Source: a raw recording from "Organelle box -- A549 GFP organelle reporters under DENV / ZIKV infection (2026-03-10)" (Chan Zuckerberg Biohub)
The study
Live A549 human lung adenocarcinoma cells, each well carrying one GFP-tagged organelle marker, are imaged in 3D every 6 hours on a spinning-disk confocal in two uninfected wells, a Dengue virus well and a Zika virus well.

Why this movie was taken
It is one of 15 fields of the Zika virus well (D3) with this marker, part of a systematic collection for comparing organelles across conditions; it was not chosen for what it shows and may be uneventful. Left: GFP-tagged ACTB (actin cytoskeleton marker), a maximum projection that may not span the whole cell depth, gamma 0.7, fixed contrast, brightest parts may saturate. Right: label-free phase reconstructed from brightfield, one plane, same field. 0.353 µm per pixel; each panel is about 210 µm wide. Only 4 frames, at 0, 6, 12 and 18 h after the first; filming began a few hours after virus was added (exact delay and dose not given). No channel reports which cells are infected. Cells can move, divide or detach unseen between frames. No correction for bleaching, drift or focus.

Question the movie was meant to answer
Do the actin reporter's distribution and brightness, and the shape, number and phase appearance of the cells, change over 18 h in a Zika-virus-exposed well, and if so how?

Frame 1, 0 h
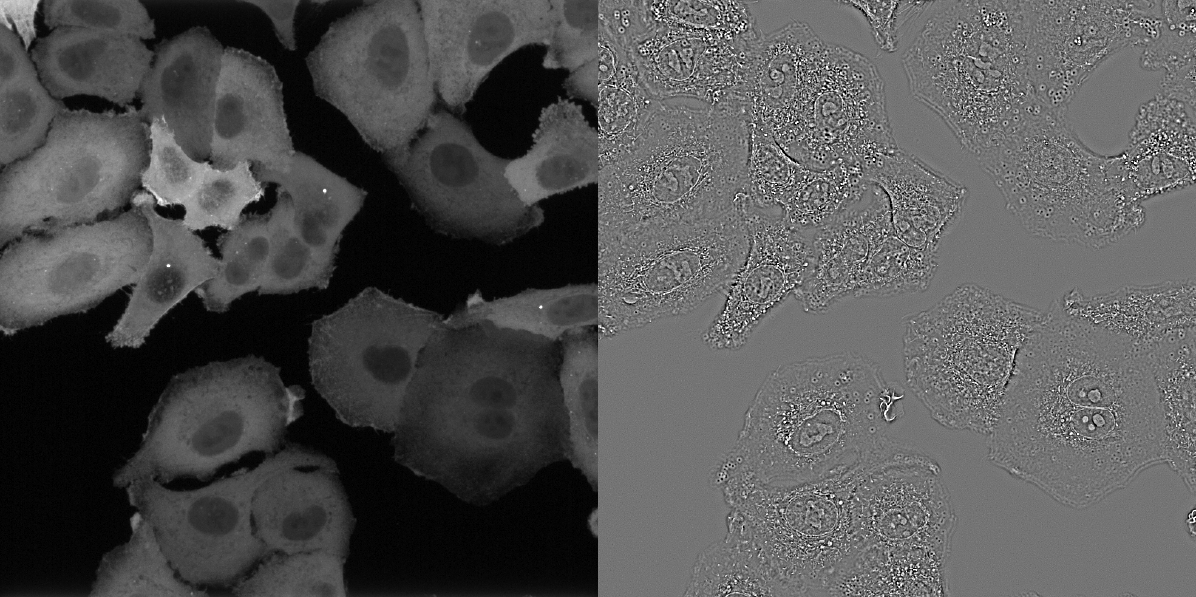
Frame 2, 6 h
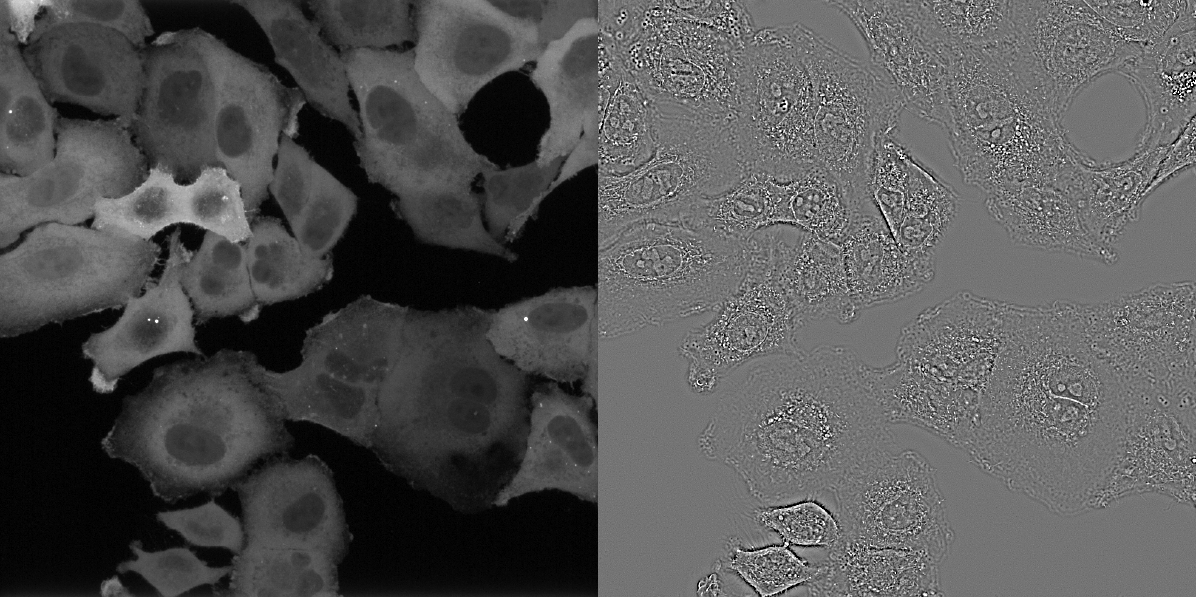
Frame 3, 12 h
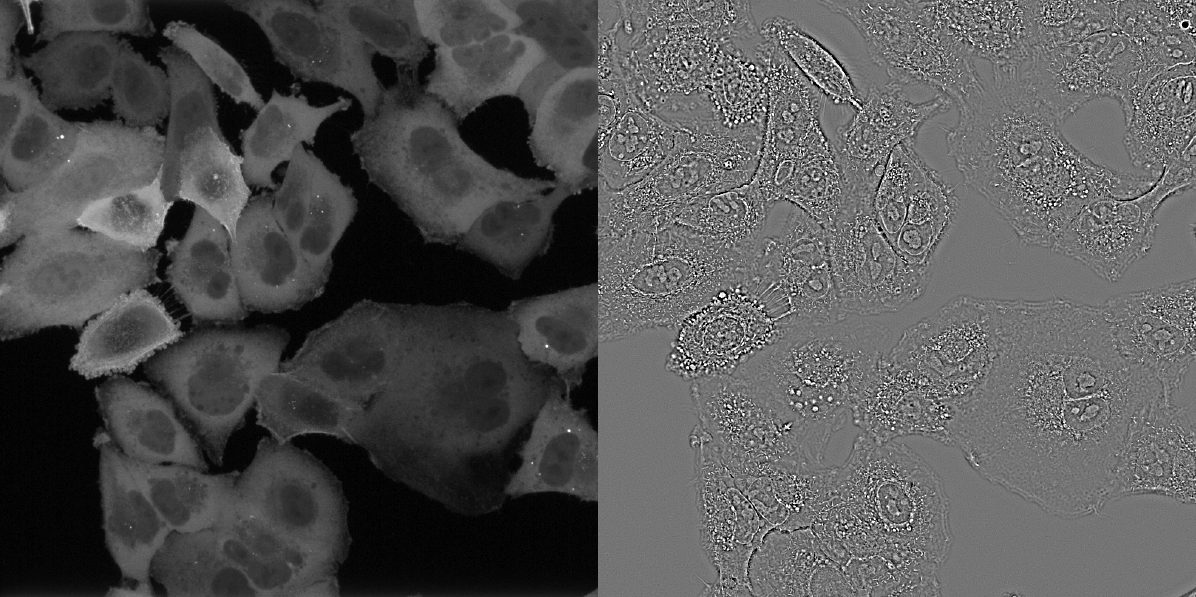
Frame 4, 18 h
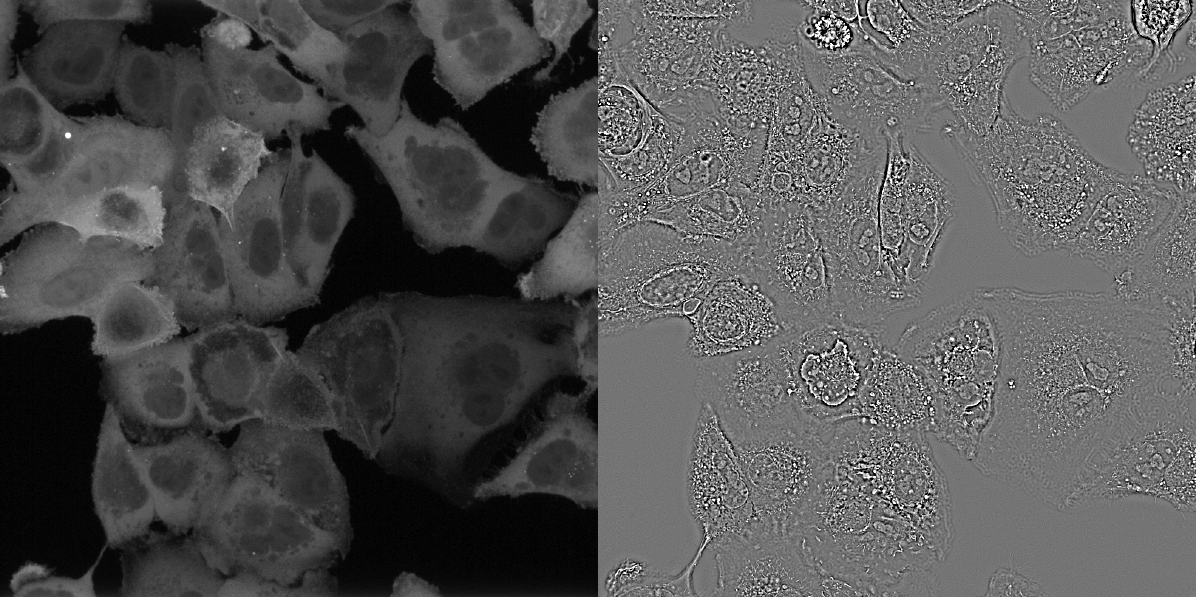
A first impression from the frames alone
A one-sided, granule-packed perinuclear zone increasingly excludes actin. The cell builds a compact zone beside its nucleus that carries about 15% less reporter than its cytoplasm at 6 h and about 45% less at 18 h, and phase shows packed granules there. Nucleus plus zone grow from about 280 to 450 µm² while the rest of the cell stays spread with diffuse reporter. Growing exclusion suggests a membrane mass dense enough to keep out soluble actin, rather than general actin loss. Clustered flavivirus replication membranes are a plausible cause, but this cell is not shown to be infected.

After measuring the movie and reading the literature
Actin-poor zone beside nuclei in virus-exposed wells
In one cell followed over 18 hours in a Zika-exposed well, an actin-poor zone formed against the nucleus; I called similar zones in 10 of 30 nuclei from Zika and Dengue wells and 0 of 36 uninfected nuclei at 18 hours, but also in 2 of 18 uninfected nuclei at 0 hours, and infection of any cell is untested.

What cannot be tested comes first: there is no viral, ER or nuclear label and no z-stack, so neither infection nor the content of the zone is shown.

What is seen is one cell beside the bay. At 0 h it has one oval nucleus in evenly labelled cytoplasm. At 6 and 12 h an actin-poor zone lies on one side of the nucleus; at 18 h it is a large dark body in what looks like a dented nucleus. Corrected for display gamma, the zone has 0.70, 0.79 and 0.50 of cytoplasmic signal at 6, 12 and 18 h. It is deepest at the end but does not rise steadily, and hand-placed regions vary enough that 6 and 12 h cannot be ranked. The nucleus darkened too at 18 h. Nucleus plus zone is larger at 18 h (444-630 µm²) than the nucleus at 0 h (about 250 µm²), but 12 h could not be segmented. Coarse granules peak outside the zone at 12 and 18 h, not at 6 h.

In a first masked gallery at 18 h I called definite zones in 10 of 30 nuclei from Zika and Dengue wells and 0 of 36 uninfected nuclei. A second gave 4 of 20 (two repeats) versus 0 of 21 at 18 h. Against this, at 0 h it gave 2 of 18 uninfected nuclei and 0 of 22 from infected wells. Counting doubtful cells removes the contrast (12/30 versus 9/36). An automatic shape score failed to separate wells and rose over time in two uninfected movies. There is one well per virus, and I had seen the movies before scoring.

The best explanation is the known flavivirus replication compartment (about 65%). Zika and Dengue are reported to gather ER into perinuclear bodies of 50-300 µm² (PMC10754076), and Zika vesicles to cluster on one side of the nucleus in about 80% of infected A549 cells at 24 h (PMC13288479). In one glioblastoma line mitochondria surround Zika factories (PMC8435300), which fits the granule rim. F-actin is reported to gather near the nucleus (PMC10766749 is not the source; it is PMC10766649), which differs in sign, though this reporter is mostly diffuse (inference).

Organelle crowding and a nuclear lobe remain possible. Maximum projection usually hides voids, so it is unlikely to create this one, but incomplete depth or a change in cell height could deepen it. Six-hour gaps hide how it formed. The dataset has no paper. What may be new is only the view of such a zone as a hole in an actin reporter.

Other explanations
1) Ordinary or stress-related crowding of Golgi, endosomes or lipid droplets, or an aggresome without virus: about 18%. For: the 2 uninfected positives at 0 h; irregular dark outlines also rise with time in two uninfected movies (0.07 to 0.43 and 0.15 to 0.43). Against: 0/36 and 0/21 uninfected at 18 h. 2) Nuclear lobe, second nucleus or micronucleus: about 12%. For: at 18 h the zone is as dark as the nucleus and merges with it; multilobed nuclei occur in uninfected wells. Against: lighter with diffuse edge at 6-12 h; no nucleolus-like bodies at 18 h. Not excluded without a nuclear stain. 3) Projection, focus or thickness effect: about 5%. A maximum projection tends to hide voids, so a dark zone means no bright plane within the imaged depth; but that depth may not span the cell, and changes in height or thickness could deepen the contrast (the nucleus darkened too at 18 h). The phase plane may lie at another depth. Against: a bounded zone with bright cytoplasm on its outer side. Six-hour sampling hides how it formed.

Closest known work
Nearest: PMC10754076 (opened): live imaging of ER gathering into perinuclear main replication compartments of 50-300 µm² in Zika-infected cells, rising from 16 h; also reported for Dengue. Same: place, size, enlargement. Differs: ER reporter and viral antigens, not actin exclusion. PMC13288479 (opened): Zika replication vesicles cluster on one side of the nucleus in A549, about 80% of infected cells at 24 h, vimentin-caged by 30 h; fixed staining. PMC8435300 (opened): EM of Zika factories in glioblastoma; in one line mitochondria surround them, but altered ER lay close to mitochondria in the other. PMC10766649 (opened): phalloidin F-actin gathers near the nucleus in Zika infection and co-localises with NS1; opposite in sign to low ACTB here, though filaments only. PMC13517270 (opened, keyword search only): Zika compartment beside the nucleus; no informative passage on actin or nuclear shape returned. Left as new: only the view of such a zone as a void in a live actin reporter.

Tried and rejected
Automatic dark-body solidity score, fraction below 0.88, 0 h to 18 h: ZIKV_2 0.32 to 0.52, ZIKV_13 0.43 to 0.50, DENV_9 0.37 to 0.42; uninfected 0.07 to 0.43, 0.50 to 0.33, 0.15 to 0.43. It does not separate wells and rises in two uninfected movies; gaps, multinucleate and overlapping cells contaminate it. First 12 h ROI set included a cell-free patch and was replaced. Counting 'possible' zones: 12/30 versus 9/36, p=0.29 as stored; the 'possible' class alone was mostly uninfected (9 of 11; in round 2 at 18 h, 5 uninfected versus 3 infected). Fisher p=0.00014 for definite zones treats cells as independent, which they are not. 22 valid 18 h nuclei recurred between rounds; I did not compute scoring agreement. Not run: remaining movies (limit of five opened), viral, ER or nuclear labels, z-stacks.

